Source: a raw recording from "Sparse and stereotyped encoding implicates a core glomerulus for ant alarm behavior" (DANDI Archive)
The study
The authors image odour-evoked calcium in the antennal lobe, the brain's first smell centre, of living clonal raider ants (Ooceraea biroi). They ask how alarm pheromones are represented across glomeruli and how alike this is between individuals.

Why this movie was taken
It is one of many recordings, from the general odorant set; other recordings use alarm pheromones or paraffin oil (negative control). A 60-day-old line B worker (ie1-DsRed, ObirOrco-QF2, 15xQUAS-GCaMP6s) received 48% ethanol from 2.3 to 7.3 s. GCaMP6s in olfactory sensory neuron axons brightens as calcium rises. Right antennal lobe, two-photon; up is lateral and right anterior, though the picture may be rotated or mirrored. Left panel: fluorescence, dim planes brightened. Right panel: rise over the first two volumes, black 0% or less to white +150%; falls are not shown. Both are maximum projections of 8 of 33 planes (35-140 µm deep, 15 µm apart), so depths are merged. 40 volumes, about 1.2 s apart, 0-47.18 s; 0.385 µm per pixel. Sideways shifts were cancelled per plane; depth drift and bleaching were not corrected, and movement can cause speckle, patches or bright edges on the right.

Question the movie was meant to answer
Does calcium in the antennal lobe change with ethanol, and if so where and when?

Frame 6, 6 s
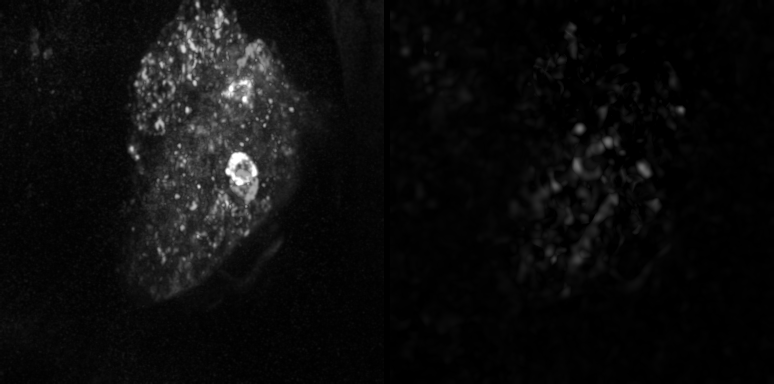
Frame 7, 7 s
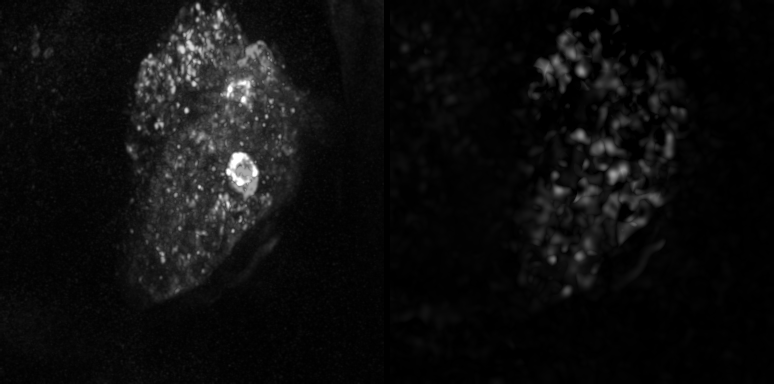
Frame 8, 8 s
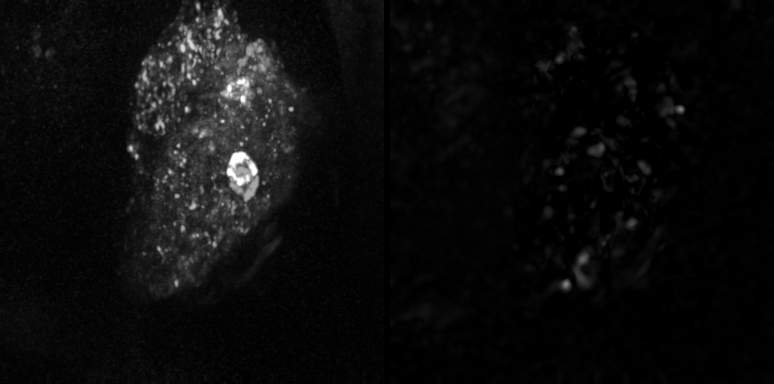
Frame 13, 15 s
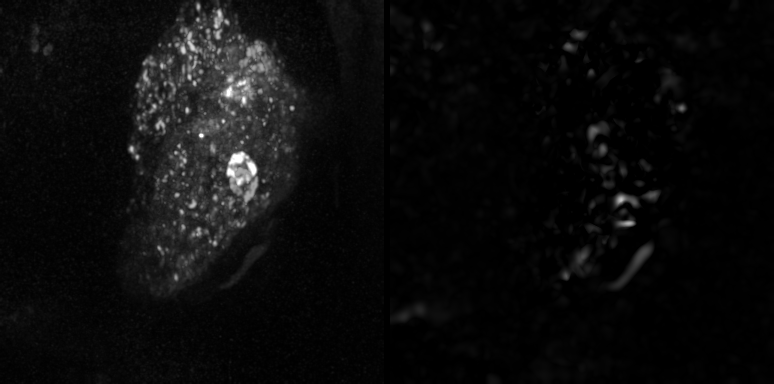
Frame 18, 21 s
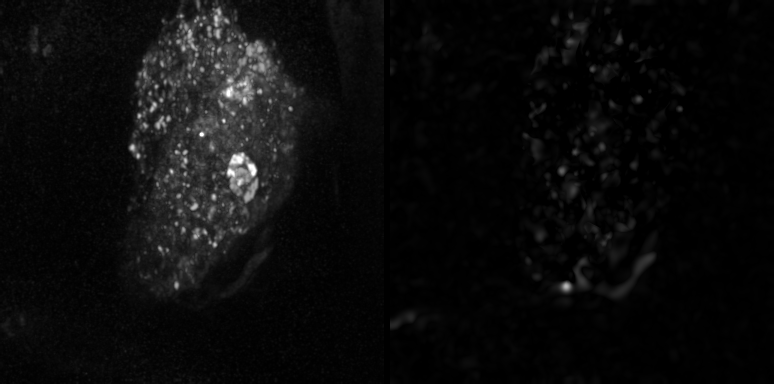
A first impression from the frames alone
One group of sensory terminals brightens during the ethanol pulse, peaks after it and fades slowly. In the frames, a compact spot is present by 6-8 s at nearly the starting depth. It strengthens to about 13 s, stays strong at 16 s, then fades through 21 s and is near rest at 28 s, while its surroundings barely change until about 19 s. Abrupt whole-lobe steps mark the movement elsewhere, so this gradual rise and fall better fits calcium building in Orco-positive terminals and clearing (inference). It is smaller than most glomeruli, so only part of a glomerulus, or a few axons, may be responding. A residual depth offset could also produce it.

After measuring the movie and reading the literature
One tiny spot glows slowly around an odour
In one ant's smell centre a single spot about 3-4 µm wide nearly doubled in brightness around an ethanol puff and faded over some 20 s, which is probably calcium in a few nerve endings, but neither the calcium origin nor the link to ethanol is proven.

First, what went against the reading. A symmetric search over all six movies for compact changes in depth-matched surroundings found 24 rises and 25 falls. Slow rising spots are thus not shown to be a common biological event, and I withdraw that. The repeat ethanol trial of this ant does not clearly show the spot, though matching the place is insecure (local r 0.61-0.67). Blank trials and the full stack, which the causal claim needs, were not available.

What is seen: one spot, in one movie. It goes from about 70-80 in frames 1-5 to 107 at frame 6, 141 at frame 12, about 105 at frames 17-18 and 75 at frame 24, with surrounding tissue at 59-69. The first reader's description of place, size and course is right, except that its onset cannot be seen: frames 3-5 lie at another depth.

Could the making of the movie have produced it? Yes in part. It is a maximum projection of 8 of 33 planes 15 µm apart, so a punctum moving into a sampled plane would brighten. The display is gamma-corrected, and the dF/F panel takes the largest rise among planes and hides falls. Movement and event overlap in time: background components explain 60-84% of the trace. Frames 1 and 24 match the event only moderately (local r 0.77-0.92). Against a depth cause, frames 2 and 25, before and after, have surroundings like those of the event (mostly 0.91-0.95), yet a dim spot. In that comparison it is the largest of 59 depth-matched rises and exceeds all 69 falls; for the late part, it is second of 69 rises and above all falls. I put calcium at about 70%.

Cause is untested. Onset between 1 and 6 s fits the 2.3 s pulse start. Two depth-matched spots in other recordings of this ant start only near frames 19-20, well after the odour, so timing alone is weak evidence. A striking bead-like late event in another ant fails the depth match (r 0.80). Hence about 40% for an ethanol response, 30% for calcium unrelated to odour and 30% for depth.

The nearest opened paper is PMC5960692: fly sensory axons can show prolonged calcium after odour, by glomerulus. Left as new is a sub-glomerular spot in an ant, n = 1. The source paper could not be read. Interest is modest until the raw stack is registered in three dimensions.

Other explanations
1. Residual depth or tilt offset, about 30%. For: event coincides with one movement state, one other punctum (y 108, x 291) changes as much in depth-matched frames and flickers with movement, rises and falls are equally common. Against: matched frames 2 and 25, gradual decay.
2. Calcium unrelated to odour (spontaneous, mechanical, preparation damage or photostress), about 30%. For: hand-picked late starts at about frame 20 (rec_16004178; depth-matched 0.71) and frame 19 (rec_16004442; 0.65). Against: no blank trial; only these two clear late starts pass the matching, both in this same ant.
3. Prolonged ethanol response of part of a glomerulus, about 40%. For: timing; prolonged ORN axon signals exist in flies. Against: not clearly repeated.
4. Slow GCaMP6s decay alone: unlikely; signal strengthens to frame 12, after odour end (sensor decay of about a second is established knowledge).
5. Drifting debris: unlikely, the spot stays in place.

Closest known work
Nearest: PMC5960692 (opened, passages): fly ORN axons show on, off and prolonged calcium responses outlasting odour; same compartment and outlasting signal, but whole glomeruli and reproducible; left as new is only the sub-glomerular size and the ant, in one event. PMC6581506 (opened, passages): sustained fly ORN terminal calcium, but during continuing stimulation. PMC11265976 (opened, passages and Methods): same ant, line and method, ethanol included; glomerulus-level, nothing on such spots in the passages read. PMC13733831 (abstract only available): spontaneous OSN calcium in pupal O. biroi; differs in stage. PMC13066794 (opened, passages): post-odour activity in second-order cells of locust and mouse.

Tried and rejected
Claim that slow compact events are a common class: withdrawn; the same detector, with local r at least 0.9 and contrast at least 0.35, gives rises/falls main 4/2, rec_16004178 5/4, rec_16004442 6/8, rec_15994542 3/6, rec_15991473 6/4, rec_16001637 0/1, and at contrast 0.45 or more 7 against 6. Bleaching or decaying activity could make some falls, so this does not disprove calcium events. Of 13 hand-picked spots, 5 are not in the count: rec_16004442 (130,211, y,x; ring r 0.96 with another baseline), rec_15994542 (202,206), (161,222; r 0.85) and (70,194), rec_15991473 (99,224). Whole-lobe correlation as depth measure: too coarse. Regression on background components: cannot separate event from movement. Same-place search after registration (lobe r 0.94-0.95) found no clear repeat. Most automatic hits in the main movie follow the depth steps. rec_16001637: spots jump with movement.

